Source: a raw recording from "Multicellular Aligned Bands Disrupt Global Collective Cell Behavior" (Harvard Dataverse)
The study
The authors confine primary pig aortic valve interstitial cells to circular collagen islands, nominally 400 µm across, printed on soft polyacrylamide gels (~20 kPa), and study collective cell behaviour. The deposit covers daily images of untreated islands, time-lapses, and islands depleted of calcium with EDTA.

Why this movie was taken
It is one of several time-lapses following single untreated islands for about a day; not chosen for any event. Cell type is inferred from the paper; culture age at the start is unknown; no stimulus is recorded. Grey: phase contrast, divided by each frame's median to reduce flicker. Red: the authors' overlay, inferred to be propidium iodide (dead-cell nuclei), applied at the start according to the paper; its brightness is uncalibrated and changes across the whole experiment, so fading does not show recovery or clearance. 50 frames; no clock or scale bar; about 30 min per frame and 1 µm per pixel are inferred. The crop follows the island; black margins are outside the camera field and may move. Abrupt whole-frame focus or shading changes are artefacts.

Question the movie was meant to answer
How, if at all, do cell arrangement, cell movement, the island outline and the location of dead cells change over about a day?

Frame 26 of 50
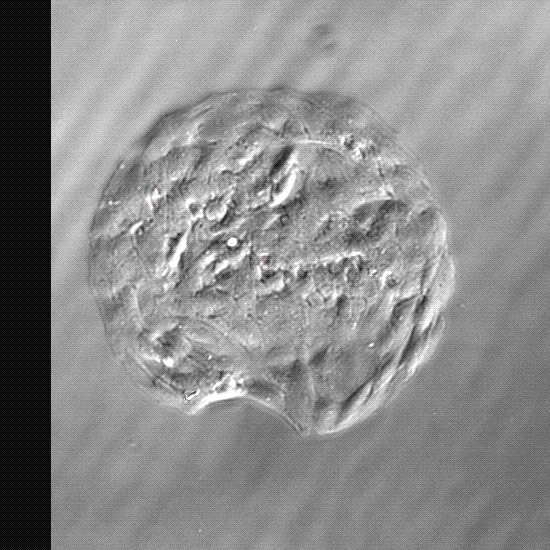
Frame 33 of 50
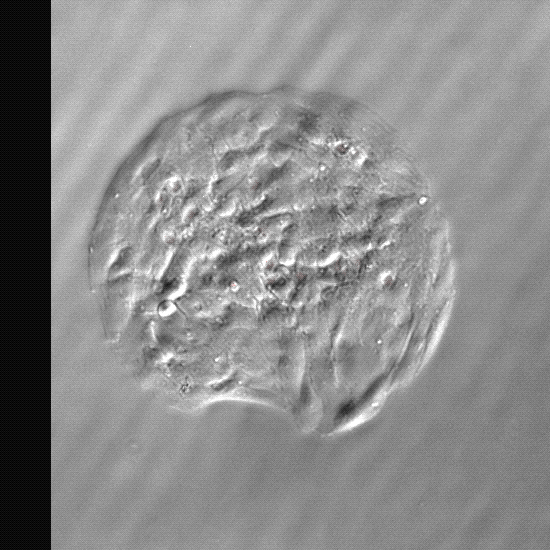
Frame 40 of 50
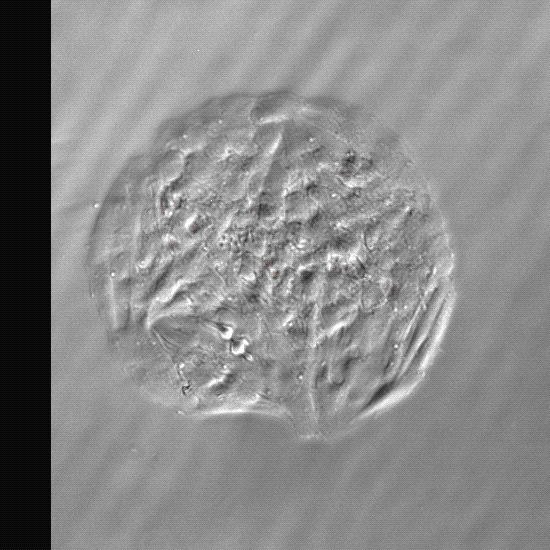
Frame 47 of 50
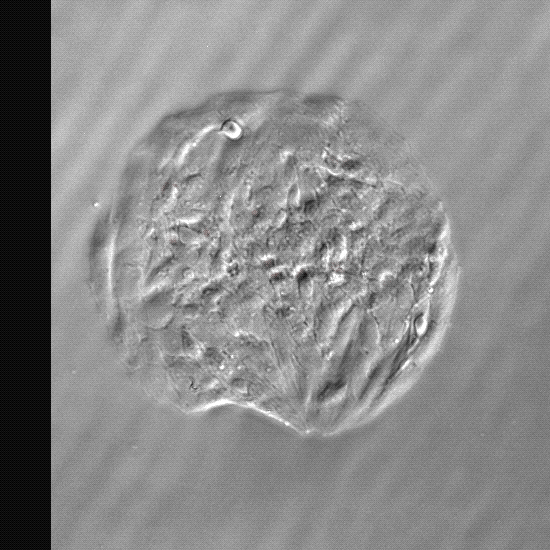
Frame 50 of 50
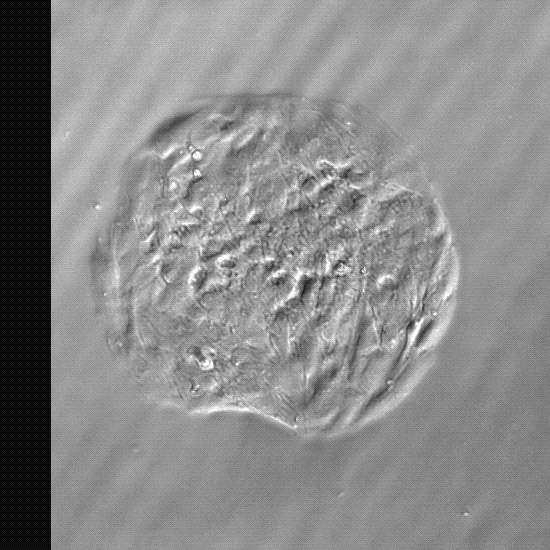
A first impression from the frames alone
A second inward step forms on the upper-left rim, out of phase with the bottom notch. Seen: the upper-left outline is a smooth curve in frames 26-38. By about frames 41-45 it has a blunt corner and a short inward-stepped edge, which soften again by frames 47-50. Small bright specks just outside or on the left rim barely move in the crop over frames 36-50, so a registration jump is an unlikely cause. The notes report a roughly stable outline and do not describe this step. Order of events: the upper-half remains move inward and the bottom notch fills (frames 33-40), the upper-left edge steps in (about 41-45), the bottom edge bows in again (about 44-47), and the upper-left dead pair moves back toward the rim. Inference: opposite parts of the contractile sheet may be mechanically coupled, with one edge yielding as the other recovers. One cycle cannot establish coupling, and a thin spread lamella at the rim could be hard to see.

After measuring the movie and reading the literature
Rim dent forms and shifts along island edge
Near the end of the movie one stretch of the cell island's upper-left edge pulls in by roughly 6-12 micrometres and the dent shifts along the rim; similar steps are visible on 3 of 3 untreated sister islands, and nothing shows that it is mechanically tied to the dent at the bottom.

The test that would decide mechanical coupling, traction or cutting one edge, cannot be run on these images, and the correlation test that can be run came out against it.

The step itself is real, one event in one island. After jitter correction the rim at 215-222 degrees drops from about 175 to 169 px in frames 41-44 and returns to 178 px. Next door, at 198-206 degrees, it falls from 179 to 167 px by frame 50. Overlays show the trace on the visible boundary and the dent shifting down the left rim, so it does not simply soften. A threshold measure without a time prior agrees in only 3 of 6 sectors and elsewhere often catches background, so exact depths are uncertain. Crop jitter is as large as the step, but cannot change neighbouring sectors relative to each other. Background division and contrast scaling could hide a thin lamella; none is visible. Separate cell fronts and a cleft are.

The order of events holds: the bottom notch is fullest at frames 38-39, deepest at 45-46, and the dead pair moves back outward. But the sites are about 115 degrees apart, not opposite.

The step follows the notch with r = -0.74 at three frames' lag, yet phase-randomised series match that in 10% of cases and the zero-lag value is -0.30, p = 0.44. Other sectors of this island reach similar values at other lags and signs. In 3 of 3 sister islands, 23-39% of sector pairs 100-180 degrees apart reach that strength, often with positive sign, and nearer pairs show similar negative rates. The positive control used overlapping sectors, so weak coupling is not excluded.

The ordinary reading fits better: rim cells extend, retract and slide along the adhesive boundary. Steps are visible in 3 of 3 sister islands, and automatic outlines, which are loose, count 8, 12 and 7 dips in 14-1, 2-2 and 10-1. That one cell's retraction caused this step is untested, because cell borders here are indistinct.

The dataset record does not mention the step; the source paper could not be opened. The nearest paper opened, PMC11285874, reports repeated protrusion and retraction within about 15 um of an adhesive boundary on polyacrylamide; PMC8478414 reports fibroblast sheets retracting on soft substrates. What remains new is only the cell type.

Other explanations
1. Mechanical coupling of distant edges (the reader's inference), about 5%. Tests needed: traction or cutting (cannot be run here) and correlation across islands (run, came out against). For: 1 event; step follows notch filling by about 3 frames, r = -0.74. Against: phase-randomised p = 0.10; zero-lag r = -0.30, p = 0.44; other sectors of this island reach +0.75, -0.72 and +0.71 at other lags; in 3 of 3 sister islands 23-39% of sector pairs 100-180 deg apart reach |r| >= 0.74, about half or more positive, with similar negative rates at 54-100 deg. Weak coupling cannot be excluded from 25 frames and one event. The positive control used overlapping notch sectors (r = 0.88, p = 0.004), so sensitivity to weak coupling is unknown.
2. Crop jitter or shading alone, about 4%: jitter is as large as the step, but neighbouring sectors change shape relative to each other.
3. A thin lamella fills the step, about 8%: none seen, but striped background limits sensitivity.
4. Rounding for division of a rim cell, about 3%: a round cell near the upper rim appears at frame 47, after the step.

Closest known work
PMC11285874 (passages opened), the nearest: cell aggregates on adhesive micropatterns on polyacrylamide; within about 15 um of the adhesive boundary, protrusions extend and retract repeatedly and the monolayer there is transient. Same: confined islands on polyacrylamide, similar depth of edge movement. Differs: 3D aggregates with inward flow, not valve-cell sheets; distant edges not compared in the passages read.
PMC8478414 (passages opened): rat embryonic fibroblasts on 344 um circles; sheets retract on soft substrates and outermost cells do not fully cover the pattern boundary. Differs: whole-sheet condensation and radial alignment, not local transient steps.
PMC4766498 (search result only): induced fibroblast edge protrusion and retraction.
Left as new: only that such local edge movement is seen in these valve-cell islands.

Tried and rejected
Stripes as the only fiducial: differ from the speck by up to 3-4 px. Free edge trace: jumped to inner ridges after frame 45, replaced by a trace with a time prior. Threshold edge without prior: often caught background, agrees in 3 of 6 sectors. Texture outline of island 1-1: failed on stripes, its dips discarded; sister outlines run slightly outside the cells. Two lower specks: too faint. Frames 1-25: black margin hides much of this rim. Traction, cutting and cell labelling: not available.

